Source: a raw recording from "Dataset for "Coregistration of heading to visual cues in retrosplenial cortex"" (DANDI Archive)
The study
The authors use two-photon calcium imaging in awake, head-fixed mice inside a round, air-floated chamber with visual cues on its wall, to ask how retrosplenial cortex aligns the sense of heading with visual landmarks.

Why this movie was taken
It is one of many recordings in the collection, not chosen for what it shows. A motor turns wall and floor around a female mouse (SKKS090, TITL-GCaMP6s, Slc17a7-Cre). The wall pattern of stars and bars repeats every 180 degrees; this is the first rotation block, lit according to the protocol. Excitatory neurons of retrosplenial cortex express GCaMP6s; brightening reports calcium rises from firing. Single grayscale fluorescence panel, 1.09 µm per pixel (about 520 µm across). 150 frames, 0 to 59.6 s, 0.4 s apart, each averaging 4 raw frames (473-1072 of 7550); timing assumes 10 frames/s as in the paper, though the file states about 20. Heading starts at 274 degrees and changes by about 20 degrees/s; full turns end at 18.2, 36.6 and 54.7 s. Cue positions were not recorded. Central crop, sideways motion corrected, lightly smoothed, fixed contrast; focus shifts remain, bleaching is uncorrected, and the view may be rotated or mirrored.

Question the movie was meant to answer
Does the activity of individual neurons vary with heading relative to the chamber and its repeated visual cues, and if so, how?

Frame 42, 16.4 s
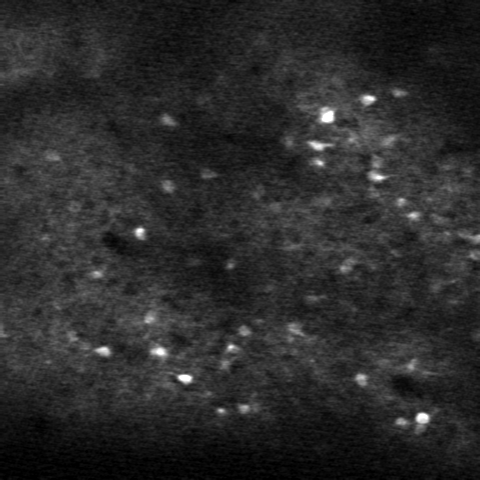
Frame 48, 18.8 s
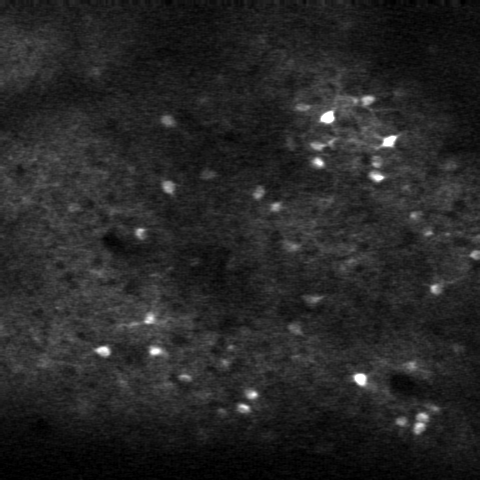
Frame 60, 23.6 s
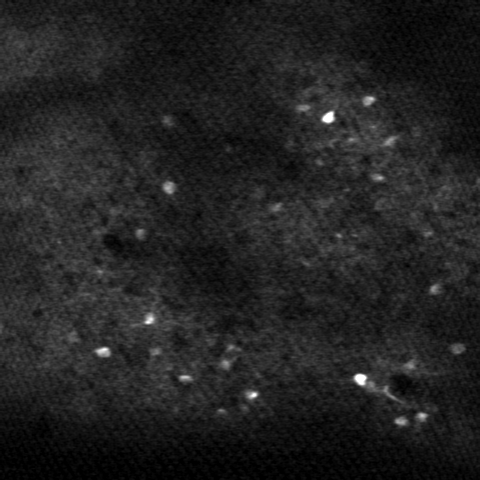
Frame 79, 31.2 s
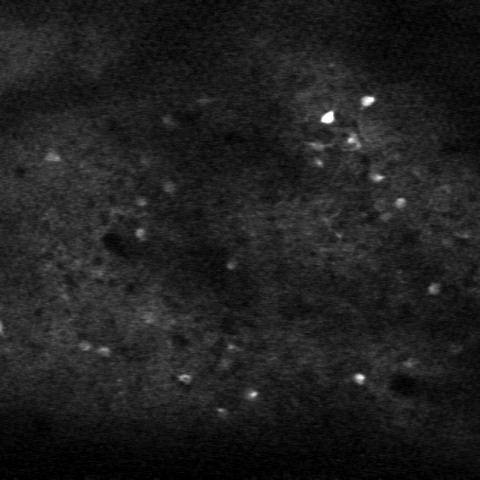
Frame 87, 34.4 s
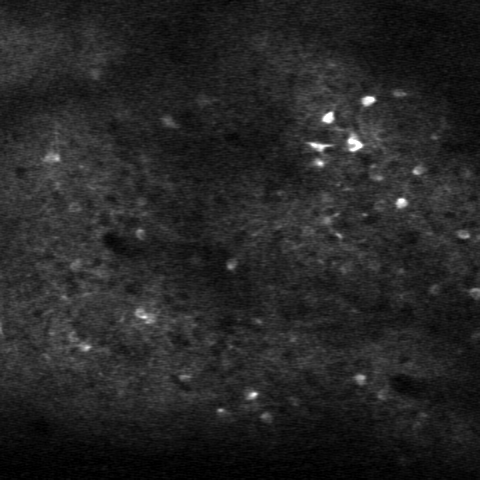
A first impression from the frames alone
Shared shifts of the imaged tissue seem to cluster at two headings in each turn. Seen: large shared appearances of somata and neurites come at 16.4, about 34.4-35.2 and 52.4 s. By the stated turn times these are all about 315-335 degrees into turns 1, 2 and 3. A second group comes at 20.8-22, 40.4-41.2 and 58.8-59.6 s, about 50-95 degrees into turns 2, 3 and 4. My summary said only that shifts occur at many headings, and others do (near 2, 8.4 and 30 s). Inference: the motor may tilt the stage at fixed angles, the mouse may step at particular floor or cue positions, or arousal may follow certain cues. Any of these would make focus mimic heading tuning. The gap neuron's rises at 16 and 35 s fall inside the first group. With about ten shifts and three turns, chance clustering is possible.

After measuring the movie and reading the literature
Focus jumps are real; heading link unproven
While a chamber turned around a mouse, the imaged slice of its brain clearly slipped in depth at least once and probably at three other moments, but whether these slips favour two chamber angles cannot be told from three turns, and four other rotating recordings show no consistent pattern.

No z-stack, behaviour video or full recording could be examined, so depth in microns and the cause are untested. What can be counted is this: 6 of 6 of the reader's events are detectable without knowledge of heading, but only 4 of 6 are field-wide in a four-quadrant test, and one of those, at 16.4 s, is a clear lasting change of plane.

When cortex moves up or down under a two-photon microscope, another slice enters focus and many cells appear or fade together. Movement tied to chamber angle could then resemble heading tuning. I followed dark holes left by nuclei and small vessels, after filtering a periodic interference pattern. At 16.4 s the pattern changes and stays changed with brightness matched. At 34.8, 40.4 and 58.8 s all four quadrants move the same way, some weakly; at 52.4 s they disagree. Firing contributes strongly: 105 of 198 bright spots follow background brightness, while 47 follow the depth measure once brightness is removed, against 0-3 for shifted controls.

The heading claim is weaker than the shifts. Near 320 degrees a field-wide shift occurs in 2 of 3 turns, with sizes 0.114, 0.044 and 0.004. In the 70-degree group 2 of 4 turns rise. The six selected events give p=0.008, the reader's nine 0.18, my eight consensus onsets 0.09, and nine with the 2.0 s event 0.015; the windows came from the same data. Turn-by-turn tests give 0.18-0.57. Against a null reading, average peaks fall at 320 and 90 degrees, and the test found only 57% of injected bumps of size 0.05. Chance clustering is therefore likely but not shown.

Other movies: none of four other rotating recordings shows consistent locking, including seven turns in the same mouse; one of 20 tests reached 0.009, at a different heading. Lasting plane changes larger than any in the constant-heading movie occur in 5 of 5 rotating movies and 0 of 1 constant-heading movie. That suggests rotation or the stepping it provokes matters, without implying a fixed angle; one control with an uncertain motor state cannot settle it.

Frame averaging could not create the lasting change, but a three-turn excerpt can create a cluster. The nearest opened paper, PMC7318612, already shows axial movement tied to running altering apparent activity. The source describes lateral registration only in the passages read. What is left as new is a possible heading preference, which I put at 13%.

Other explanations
1. The mouse moves or is aroused at particular cue or floor positions: about 15%. For: paired phases, and neuropil brightens. Against: the two phases are about 110 deg apart, not the pattern's 180; seven turns in the same mouse show no locking.
2. Motor or chamber tilt at fixed angles: about 8%. For: lasting changes appear in 5 of 5 rotating movies and not in the constant-heading one. Against: 0.114, 0.044, 0.004 over turns, and the 16.4 s shift outlasts the angle.
3. Mainly shared activity, with focus change only at 16.4 s: about 15%. For: 105 of 198 spots follow neuropil brightness, and 34.8, 40.4 and 52.4 s leave no lasting change. Against: 47 of 198 follow the depth proxy with brightness removed.
4. Interference hatching: about 2% as main cause; its roughly 16 s recurrence is not the 18.3 s turn and it was filtered.

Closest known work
PMC7318612 (Ryan et al. 2020; opened) is nearest: axial shifts of several microns in head-fixed mice, tied to running, change ROI brightness and its apparent relation to speed. Same: axial movement can mimic activity. Differs: V1 synapses, treadmill, z measured with a vessel dye, no heading. Left as new: at most an unproven possibility that such shifts favour chamber angles; the shift itself is not new.
PMC7906988 (air-floated track, hippocampus; passages opened): lateral registration; no axial test in the passages returned.
PMC10082791 (source; opened): same data, no axial analysis found.
PMC10932540 (retrosplenial head direction, tetrodes; abstract start only): no imaging focus.
Eight searches found no report of heading-locked focus shifts.

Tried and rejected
Whole-image sharpness and texture were rejected as depth measures because hatching dominates them. A circular shift of the whole trace was not used, since steady rotation makes it nearly uninformative; each turn was shifted independently. Sliding step detection gave 12 changes at scattered phases (Rayleigh p=0.30), several on hatched frames. My earlier use of the constant-heading movie as evidence for focus jumps was withdrawn after checks. A first gap-neuron ROI was misplaced and replaced. A two-pairs test on four onsets (p=0.0009 naive, 0.012 at 12 deg resolution) was rejected as post hoc. The depth proxy is unsigned and uncalibrated.
Averaging four frames can blend planes and blur onsets but cannot create the lasting 16.4 s change; rigid alignment could distort texture slightly. Excerpting 600 of 7550 raw frames leaves about three turns, which can itself produce an apparent cluster.

